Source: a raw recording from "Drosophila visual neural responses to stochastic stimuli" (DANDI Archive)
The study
The authors image neurons of the motion-detection circuit in the optic lobe of living fruit flies during visual stimulation. They alter ion channel expression in single cell types to ask how the timing of excitatory and inhibitory inputs bears on the speed tuning of motion detection. Tm3 is one of the excitatory medulla inputs to the direction-selective T4 cells.

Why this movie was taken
It is one of many recordings collected to measure responses of a given cell type with or without a manipulation; it was not chosen for what it shows and may be uneventful. This female fly carries RNAi against the calcium channel cacophony in Tm3. The single panel shows two-photon fluorescence (930 nm) of GCaMP6f in Tm3 axons, brighter when calcium rises. The clip runs 0 to 59.69 s (195 frames, each averaging 4 raw frames, so about 0.31 s apart; timing assumes the stated 13 Hz, as the file also says 3 Hz). Stimulus content and times in the clip are not stored; horizontal stripes or uniform flicker are probably stray stimulus light. Scale is not recorded. Frames appear already motion-corrected, so jumps or black margins may occur; 1 px smoothing, fixed contrast, no bleaching correction; orientation may be rotated or mirrored.

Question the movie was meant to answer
How does calcium in Tm3 axons behave over time during visual stimulation when cacophony is targeted by RNAi?

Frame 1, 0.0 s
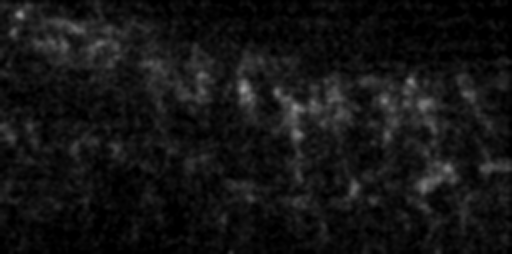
Tm3 neurons carry ON signals through the medulla, one cell type repeated across retinotopic columns. In normal flies, light hyperpolarizes L1, L1 releases less glutamate, and Tm3 is relieved of chloride-channel inhibition; GABAergic inhibition also shapes this ON response, so the relief is not purely a one-synapse effect [PMC6845231]. Tm3 depolarizes, voltage-gated channels admit calcium into its axon, and acetylcholine is released onto T4 dendrites in layer M10, where fast Tm3 excitation combines with other inputs to produce direction selectivity. Tm3 axons also continue to the lobula. Cacophony, the fly Cav2 channel, is the main presynaptic calcium source at many fly synapses, so its RNAi should weaken or reshape these calcium transients, although remaining channel protein and other calcium channels could sustain some. How much channel is lost cannot be judged here.

At this first moment the Tm3 axons hold low calcium, with GCaMP6f only modestly above noise. The denser band of swellings is probably the M9/10 terminals that contact T4, facing the chiasm; the patchier band is then probably M5, and the shafts leaving its far side run outward toward M1. Other flies of this set, in which three bands can be seen, suggest this orientation. A few varicosities outshine their neighbours, but one frame cannot separate higher calcium from more indicator or better focus, so this serves as the reference. Faint stripes, probably stray stimulus light, cross the tissue.

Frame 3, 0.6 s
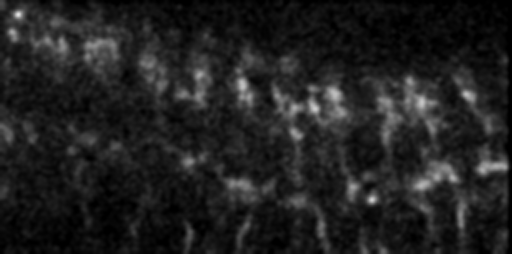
Tm3 calcium probably rose together across many columns, mostly in the last 0.3 s. The arbors in both layers are little changed at 0.3 s, then brighten at 0.6 s, and the shafts running outward from the M5 arbors become distinct. The probable stray-light stripes have already vanished at 0.3 s, so a change in the stimulus apparently came just before the rise. Full-field light or a wide bright stimulus would relieve many Tm3 cells of L1's inhibition at once. Depolarization spreading along each axon would then open calcium channels in both arbors, through spared Cacophony or other channel types, so the knockdown would not have silenced these axons.

The rise is not fully secure. The arbors also sharpen and the thin outer shafts appear almost from nothing, so a small shift in focus could account for part of it, although thin shafts with little indicator are also the first to emerge from noise when calcium rises. A return toward the starting level with the arbors still sharp would favour a calcium transient; sustained brightness would leave either possibility open.

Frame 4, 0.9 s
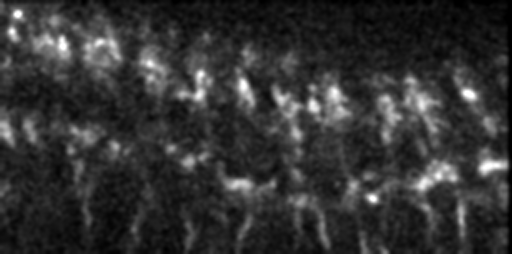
Tm3 calcium continues to rise, probably in nearly all columns together. M9/10 and M5 arbors that had partly risen at 0.6 s now reach about two and a half times their starting brightness, and every group of columns passes the halfway point of its rise at nearly the same time, just after 0.6 s. The columns that looked faint at 0.6 s gain most in absolute terms in the M9/10 band, but they are not clearly later than their neighbours. A shared rise like this fits full-field or wide-field light relieving many Tm3 cells of inhibition at once, more than an edge sweeping across the retinotopic array, although an edge crossing within one 0.3 s sample would escape notice. Differences in Cacophony loss between cells do not visibly stagger this onset.

The arbors keep their shapes while brightening, and the outer shafts strengthen along with them, which favours calcium entry over a change of focus. No decline is yet visible.

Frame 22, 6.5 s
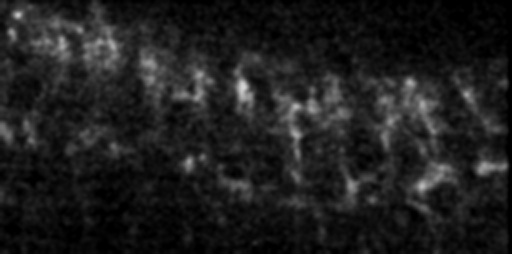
Tm3 calcium probably stays raised for several seconds, then falls in most columns between 5.5 and 6.5 s. Arbors in both layers sag by about a fifth near 2.5 s, recover fully by 3.1 s and are brightest between about 3.7 and 4.9 s, so there is no run-down during this high phase. Tm3 responds transiently to light steps in other work [PMC6845231], so a plateau this long would suggest repeated or fluctuating stimulation rather than one step. The probable stray-light stripes return at 5.2 to 5.5 s, just as the fall begins, so a stimulus change again seems to lead the calcium change. Loss of ON drive would let L1's inhibition return, close the remaining channels and leave pumps to clear the calcium.

The shafts outward of M5 weaken first and are nearly gone at 6.5 s. A change of focus could contribute, but a bright M5 arbor at one end of the band halves within an unchanged outline over the same second, so the shafts' loss is not selective. The M9/10 terminals fall more slowly than either, perhaps because larger boutons hold more calcium to clear.

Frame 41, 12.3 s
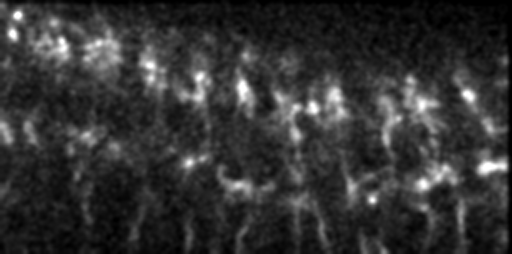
Tm3 calcium probably drains to a floor by about 8.6 s, stays there until 10.2 s, then climbs far past its 6.5 s level by 12.3 s, reaching about two and a half times the floor. The probable stray-light stripes persist through the low phase and fade by 10.5 s, exactly as calcium rises, so the return fits renewed ON drive reopening calcium channels along each axon, with spared Cacophony or other channel types still admitting calcium.

The rise is graded and uneven this time. Most M9/10 and M5 arbors are already halfway up by 10.5 s, while columns at one end of the band, in both layers, reach halfway roughly 0.8 s later, after a brief setback at 11.1 s. Those columns may see the light later or less strongly, or their cells may differ in channel loss. The outer shafts reappear in the same 0.3 s step as the first jump in the arbors, and the arbors keep their outlines while brightening, so calcium entry explains both without the tissue having to return to focus. The recovery shows that the earlier dimming was not lasting indicator loss, but it cannot reveal how strongly the knockdown weakened the response.

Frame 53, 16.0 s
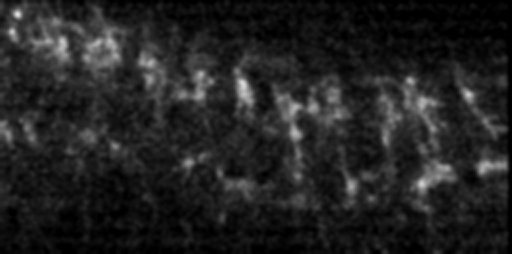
Tm3 calcium probably stays high but fluctuating from 12.3 to 15.4 s, then begins to fall. Arbors in both layers dim by about a quarter by 12.9 s, regain their peak at 14.2 s, dip again as much at 14.8 s and partly recover by 15.4 s. M9/10, M5 and the outer shafts dip and recover together. Brief ON inputs that repeatedly open the remaining calcium channels could produce these swings, which GCaMP6f could partly follow, but some blurring at 13.5 s means small movements may add to them.

The drop at 16.0 s is probably the start of a real calcium fall. The probable stray-light stripes return at 15.4 s, about half a second before it, so the stimulus seems to have changed and ON drive to have weakened. The outer shafts nearly vanish, but the bright M5 arbor and the diagonal M9/10 process at one end of the band dim within unchanged outlines. A thin arched process beside a central M9/10 arbor looks clearer mainly because its surroundings dim more. None of this can be credited to Cacophony loss without a control.

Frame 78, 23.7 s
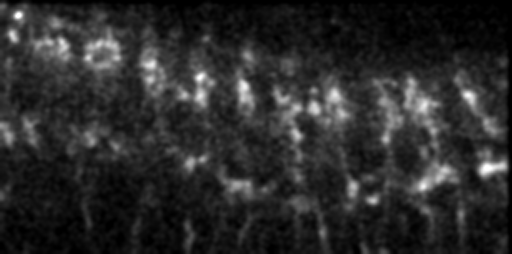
Tm3 calcium probably completes its fall by about 17.5 s, rests at a floor until 20.0 s, then rises to a new peak at 22.8 s. Arbors in both layers fade to less than half their high level and stay nearly constant through the low phase, so removal and leak look balanced once ON drive is weak. The probable stray-light stripes mark this quiet phase and fade at 20.3 s, when the first small rise appears. That timing makes a stimulus-driven cycle more likely than spontaneous movement of the brain.

The rise spreads through the cell in an order. Outer shafts brighten first, at 20.3 s, while the M5 and M9/10 arbors climb most steeply from 20.9 to 21.5 s. Thin neurites fill faster because they have more membrane for their volume, and they also lie nearer the outer medulla inputs, so calcium may appear there first; a small focus change could add to this order. After the 22.8 s peak the arbors sag slightly by 23.7 s. The bright M5 arbor keeps its outline as it brightens, favouring calcium entry through remaining Cacophony or other channels.

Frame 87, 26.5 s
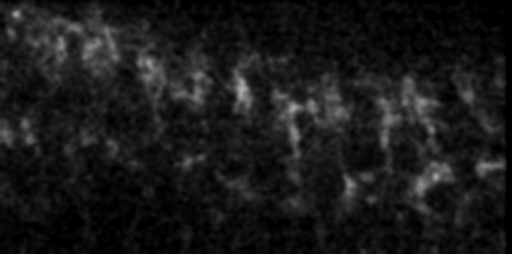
Tm3 axons hold high calcium until about 25.5 s, peaking again near 24.9 s, and then lose almost half of it within a second. Arbors in both layers dim at 25.8 s and further by 26.5 s. The shafts outward of M5 reach half their fall about 0.2 to 0.3 s before the M9/10 terminals, while the bright M5 arbor dims in place. Faster clearance from thin neurites would give this order, without axons having to leave the focal plane. The tissue does slip sideways briefly around 26.2 to 26.5 s, but the slip is smaller than the varicosities and comes after the dimming has begun.

The timing adds something new: steep falls now begin near 5.5, 15.4 and 25.5 s, about 10 s apart, and the probable stray-light stripes return with all three. A repeating stimulus therefore probably drives the cycle. Weaker ON drive would restore L1's glutamatergic inhibition, hyperpolarize Tm3 and close its remaining calcium channels. Cacophony's contribution remains unresolved.

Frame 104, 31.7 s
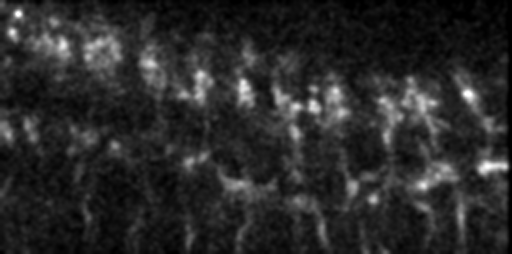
Tm3 calcium probably reaches its floor by about 28 s, stays there until 30.2 s, and then doubles by 31.7 s. The rise is stepped: arbors brighten at 30.8 s, slip back at 31.1 s and climb again from 31.4 s. The outer shafts make most of their rise in the first step, whereas the M5 and M9/10 arbors pass halfway only near 31.3 s. Several M5 arbors and M9/10 processes keep their outlines while dimming and rebrightening, which supports a calcium change; the thin outer shafts vanish largely because their weak indicator signal drops toward noise.

High phases now begin near 0.6, 10.5, 20.5 and 30.5 s and last about 5 s, and the probable stray-light stripes fade as each begins. Tm3 therefore most likely follows a repeating stimulus, through renewed ON drive opening remaining Cacophony or other calcium channels. The preceding decline spanned about two seconds, slower than GCaMP6f unbinding alone, so calcium clearance probably sets its pace. Stripes during the quiet phase caution against assuming simple darkness.

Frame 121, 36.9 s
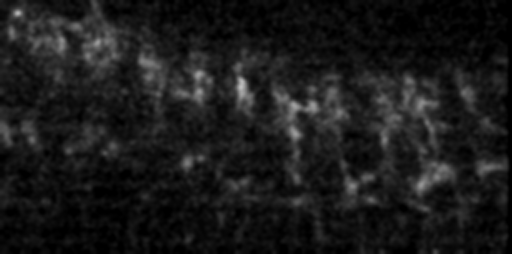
Tm3 axons hold calcium on a fluctuating plateau from 32.3 s until about 35.4 s, then lose much of it within the next second, probably as ON drive falls and calcium channels close while pumps and exchangers clear the ion. Arbors in both layers vary by roughly a tenth either way during the plateau, with no run-down; the bright M5 arbor and the diagonal M9/10 process at one end of the band keep their outlines but dim strongly by 36.0 s and further by 36.9 s. This fourth fall arrives when the 10 s rhythm predicts, strengthening the case for stimulus-locked activity.

The compartments do not empty at one rate. Outer shafts and M5 arbors drop fastest, while the central shaft between M5 and M9/10 and its neighbouring terminals lag, which probably reflects differences in volume, buffering or local channels. Small movements may contribute. Stripes, probably stray stimulus light, return with the low phase, so it need not be darkness; a steady screen could drive Tm3 less than a changing one. The sustained plateau suggests that Cacophony RNAi leaves considerable calcium entry, but its deficit remains unmeasured without a control.

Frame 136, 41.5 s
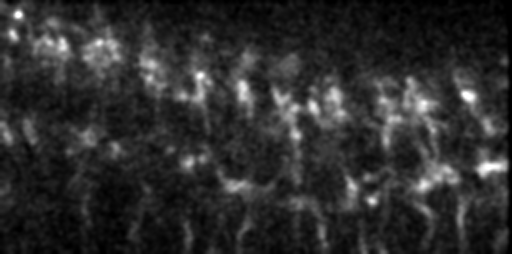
Tm3 calcium probably drains gradually until about 40.0 s, then surges within 0.6 s as renewed ON drive depolarizes the axons and reopens spared Cacophony or other channels. Arbors in both layers keep dimming to 40.0 s, then roughly double by 40.6 s. The bright M5 arbor and diagonal M9/10 process at one end of the band, largely unchanged in outline, gain strongly; M9/10 terminals toward the other end lag by about half a second and brighten further by 41.5 s. This fifth high phase again arrives on the 10 s schedule, and the probable stray-light stripes fade as it begins, supporting stimulus locking.

The order within the cell can be seen here. At 40.0 s the outer shafts are as dim as the arbors. At 40.3 s some of those shafts and the M5 arbor have begun to brighten while a central M9/10 terminal has hardly changed, and at 40.6 s all compartments surge. Calcium may therefore rise first in the outer neurites and slightly later in the terminals, although one 0.3 s sample is thin evidence. The fast onset shows rapid recruitment survives the RNAi, without revealing how much is lost.

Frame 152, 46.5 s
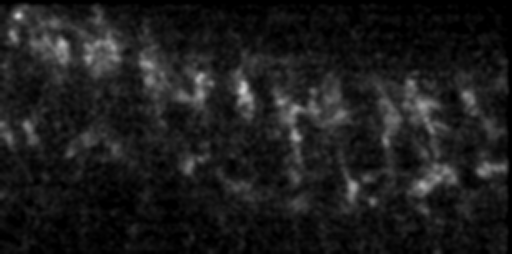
Tm3 axons hold calcium on a plateau until about 45.5 s, then lose much of it within the next second, probably because ON drive drops, calcium channels close and clearance outpaces entry. During the plateau, arbors in both layers dip by about a fifth for a single sample at 42.5 s, recover at once and are highest near 44.6 s. Entry and removal therefore seem nearly balanced, with little net channel inactivation or adaptation, perhaps because the stimulus keeps fluctuating. By 46.5 s the bright M5 arbor and diagonal M9/10 process at one end of the band dim strongly within nearly unchanged outlines, supporting a real calcium fall.

This fifth fall again arrives on the 10 s schedule, and the probable stray-light stripes return at 45.2 s, just before it. The outer shafts are still bright at 45.5 s, pass halfway by about 45.9 s and are almost gone at 46.5 s, while most M9/10 terminals reach halfway 0.2 to 0.4 s later. That small lead resembles earlier falls and fits faster clearance from thin neurites. The central shaft between the layers dims more slowly. The repeatable plateau indicates sustained calcium entry despite the RNAi, not its normal size.

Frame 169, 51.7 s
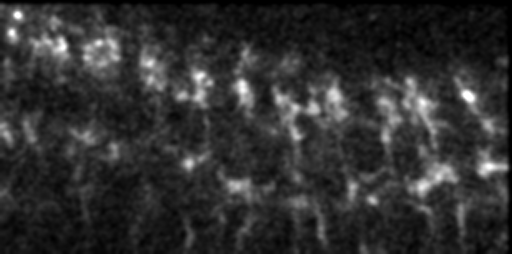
Tm3 calcium probably bottoms out about 48.3 to 48.6 s, stays low until 50.2 s, then rises in two steps as renewed ON drive reopens spared Cacophony or other channels. Arbors in both layers gain moderately by 50.8 s and much more by 51.1 to 51.7 s. This sixth high phase keeps the 10 s schedule, and the probable stray-light stripes again fade as it begins. Unlike the low phase before 40 s, calcium does not appear to drain until the end, so slow clearance alone need not set the shape of the trough.

At its dimmest, at 48.3 s, the bright M5 arbor at one end of the band loses its crisp outline, probably because its signal sinks close to noise. From 50.5 s that arbor brightens within its outline, the diagonal M9/10 process brightens sharply at a varicosity, and the outer shafts strengthen with them, favouring calcium entry in all compartments. A focus change could sharpen the second step but is not needed to explain it. The stepped onset, seen in some earlier cycles too, suggests that ON drive sometimes arrives in more than one pulse.

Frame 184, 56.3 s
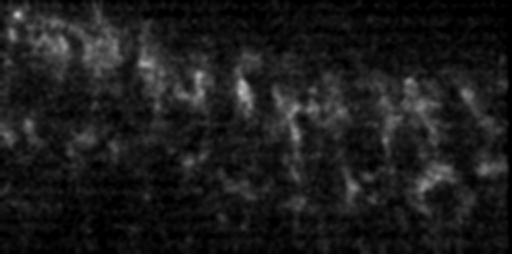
Tm3 axons hold raised but sagging calcium through most of this high phase, then rebound briefly at 55.4 s and lose much of it by 56.3 s. Arbors in both layers decline unevenly from 51.7 s to a marked low at 54.8 s, about 40 per cent below the start, and return to their earlier height at 55.4 s. The rebound argues against bleaching or lasting adaptation; weaker or more intermittent ON drive is a likelier cause, because remaining channels can evidently still raise calcium. The final fall probably follows as ON drive drops, calcium channels close and clearance overtakes entry. It keeps the 10 s schedule, and the probable stray-light stripes return with it.

The bright M5 arbor and diagonal M9/10 process at one end of the band dim strongly in place, favouring a calcium fall. The outer shafts are nearly lost, while a central M9/10 terminal and the shaft joining it to M5 dim much less, again suggesting slower clearance there. Some movement may contribute. Six similar cycles show that sustained, stimulus-locked calcium entry probably survives Cacophony RNAi; whether it is reduced needs control flies.

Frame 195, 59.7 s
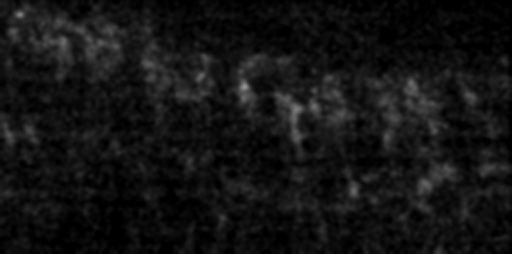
Tm3 calcium probably finishes most of its fall by about 57.2 s and then rests near its floor, with removal and entry almost balanced while ON drive stays weak. Arbors in both layers flicker slightly around this low level, including brief small rises near 57.5 and 59.1 s, and are dim again at the end. The decline after the high phase therefore lasted about two seconds, longer than GCaMP6f unbinding alone, so calcium clearance or waning input probably sets its pace, as in the earlier falls.

The compartments differ. M5 arbors and outer shafts reach their floor early, but the central M9/10 terminal, which had dimmed less than its neighbours, keeps losing brightness to the end, so its calcium probably falls more slowly. The bright M5 arbor briefly changes shape at 59.1 s, perhaps through slight movement or because its signal is close to noise; the arched process stands out beside the central terminal at 59.7 s mainly because its surroundings are dim. The clip ends just before the next rise would be due, near 60.5 s. Cacophony RNAi thus leaves Tm3 with repeated, apparently stimulus-locked calcium cycles, but whether it slows or shrinks them needs control flies.

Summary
Tm3 neurons relay ON signals to T4. In normal flies, light quiets L1, relieving Tm3 of glutamatergic inhibition, with GABAergic inhibition also involved [PMC6845231]; depolarization then opens axonal calcium channels and drives acetylcholine release. Here Tm3 arbors in two layers, probably the M9/10 terminals and M5, with shafts running outward toward M1, cycled between low and high calcium about every 10 s. High phases began near 0.6, 10.5, 20.5, 30.5, 40.6 and 50.8 s, lasted roughly 5 s at about 2.2 times the trough signal, and ended near 5.5, 15.4, 25.5, 35.4, 45.5 and 55.4 s. Plateaus fluctuated without steady decline, except that the last sagged before a rebound. The first rise was shared by all columns within one sample; some later ones reached one end of the band half a second or more late. Probable stray-light stripes were strong in every low phase and weak in every high one, switching near each rise and fall, so the cycle is almost certainly stimulus-locked. Small movements recurred, but stable outlines and parallel changes in all compartments favour real calcium changes.

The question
The movie answers partly. With Cacophony targeted in Tm3, axonal calcium still rises and falls repeatedly, with sustained high phases. The best evidence is the rises at 40.0–40.6 s and 50.2–51.7 s and the falls at 35.4–36.9 s and 45.5–46.5 s, when the bright M5 arbor and diagonal M9/10 process change strongly in place. Among the frames above, 12.3 s is high, while 0.0, 26.5, 46.5 and 59.7 s are low or falling. Remaining Cacophony, other calcium channels or internal stores could supply this calcium. The movie cannot show whether RNAi shrinks or slows responses. One control fly from the same set showed the same stripe cycle, with short calcium bursts rather than long plateaus, but its stimuli are not known to match, so the difference cannot be assigned to the RNAi.

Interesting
1. Plateaus mostly persist, although Tm3 responds transiently to light steps in other work [PMC6845231]. Repeated input, or calcium entry that inactivates little, could explain this. Moderately sure of the plateau, unsure of its cause. Test: give single steps and flicker with recorded timing, in RNAi and control flies, with voltage imaging.

2. Compartments differ in speed. Outer shafts fall with a time constant of about 0.25–0.5 s, most M5 arbors 0.65–1 s and M9/10 terminals mostly 0.9–1.5 s; shafts lead the terminals by a few tenths of a second in falls and in several rises. Volume, buffering, or channels left after the RNAi could differ; focus shifts could add to it. Moderately sure of the order. For comparison, GCaMP signals in fly motor terminals halve in about 0.5 s or more and slow when the plasma-membrane calcium pump is inhibited [PMC5818553]. Test: co-express a calcium-insensitive fluorophore, image volumes faster, and compare RNAi with control flies.

3. Tm3 is quiet and steady when the stripes are strong, and high and fluctuating when they are weak. Control and RNAi flies in other recordings mostly show the same alternation, about 5 s each way. The stripes may mark a steady screen between changing stimuli. Confident of the alternation, unsure of its meaning. Test: align the calcium to the stimulus log.

